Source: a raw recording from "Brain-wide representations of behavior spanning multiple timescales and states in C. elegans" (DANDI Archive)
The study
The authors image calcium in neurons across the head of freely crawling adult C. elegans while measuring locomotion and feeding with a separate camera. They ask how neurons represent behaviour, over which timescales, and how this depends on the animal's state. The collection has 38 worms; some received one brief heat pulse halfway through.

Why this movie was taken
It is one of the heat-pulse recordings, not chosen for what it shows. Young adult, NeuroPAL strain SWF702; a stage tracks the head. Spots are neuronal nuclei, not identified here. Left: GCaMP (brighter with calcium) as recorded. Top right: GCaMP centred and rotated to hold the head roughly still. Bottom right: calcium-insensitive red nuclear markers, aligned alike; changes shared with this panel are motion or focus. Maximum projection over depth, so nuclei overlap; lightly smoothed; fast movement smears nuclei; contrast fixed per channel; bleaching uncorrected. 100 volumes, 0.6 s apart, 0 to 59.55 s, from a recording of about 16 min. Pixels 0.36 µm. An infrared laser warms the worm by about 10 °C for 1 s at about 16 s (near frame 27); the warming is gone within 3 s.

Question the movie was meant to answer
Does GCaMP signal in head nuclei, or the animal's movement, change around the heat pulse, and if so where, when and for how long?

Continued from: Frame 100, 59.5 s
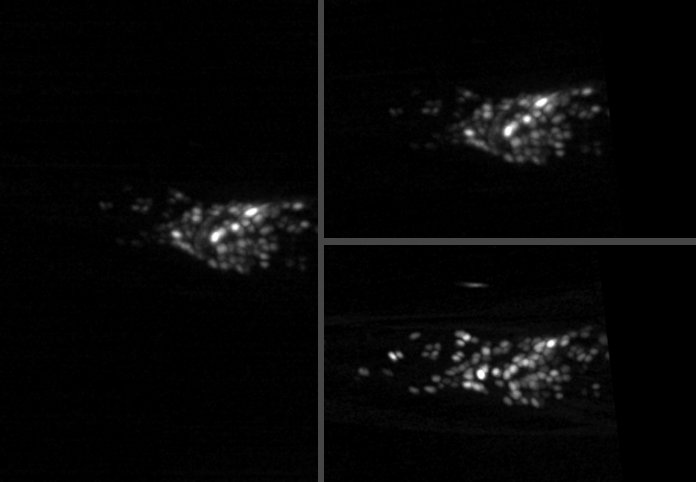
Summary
The worm's head ganglia integrate sensory input around the nerve ring and drive head and body muscle through motor neurons. Nuclear GCaMP follows their calcium with roughly a second's lag. The worm ends a short reversal at 2.4 s, then crawls forward with ventral bends about 6-7 s apart, while the anterior mid-ganglion nucleus, bright at first, fades. As heating begins it flexes ventrally (16.2-16.8 s), and at 17.4 s it starts a reversal lasting to 26.5 s. Pharyngeal pumping, about 1 per second before, stops and does not resume.

The anterior mid-ganglion nucleus and one ventral-edge nucleus brighten from about 18-19 s and peak near 23 s; the first is near baseline by 32-35 s, the second fades only partly. A dorsal group ahead of the ring does the opposite. A spindle-shaped cell, faint in red, brightens at 23.5 s and dims by 31.3 s. Ventral turns follow the reversals (27.7-31.3, 40.9-43.3, 54-56.5 s). The mid-ganglion nucleus rises weakly in a short reversal (37.3-39.7 s) and strongly in one at 46.9-53.0 s, slips, and rises again in the reversal from 57.7 s.

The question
Yes for movement; GCaMP changes mostly with movement. Ventral flexion at 16.2-16.8 s (frames 28-29) leads into a reversal from 17.4 s (frame 30) to 26.5 s (frame 45), the longest and fastest of the minute, and feeding stops. Two other heated worms also began reversing within about 2 s of the pulse, but this worm and unheated ones reverse spontaneously too, so evoked escape is likely, not proven. No nucleus shows a separable GCaMP change during the warmth itself (frames 27-29), and frame 30 is too smeared to judge. GCaMP then rises in the anterior mid-ganglion nucleus (about 18 to 32-35 s, frames 31-60) and ventral-edge nucleus, falls in the dorsal pre-ring group (18-26 s, frames 31-44), and rises in the spindle-shaped cell behind the ganglia (23.5-30.1 s, frames 40-51). The neuronal changes recur with later reversals, so they follow backing rather than heat.

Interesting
First, the mid-ganglion nucleus tracks reversals, lagging them by about a second, and the ventral-edge nucleus joins it in the two long ones. In an unheated worm, mid-ganglion and ventral-edge nuclei also brighten in spontaneous reversals. They may be reversal premotor neurons, possibly AVA-type; in other work AVA is active during backward locomotion (PMC8439659). Confidence is high for the correlation, low for identity. Use NeuroPAL identities and red-normalised traces over the full recording, then silence candidates.

Second, the spindle-shaped cell has one calcium transient of about 7 s, filling processes at both ends. It may be the head mesodermal cell, which fires about every 50 s with defecation (PMC10349088). A similar dorsal cell fires about 6 s after the pulse in another heated worm, but also in an unheated one, so heat is not required. I am confident of the transient; identity is a guess. Check recurrence across the full recording and film expulsions.

Third, the dorsal group ahead of the ring dims during reversals and brightens as forward movement and ventral turning resume. It could serve either forward crawling or ventral bending; confidence is moderate. Separate the two by comparing straight forward runs with turns.

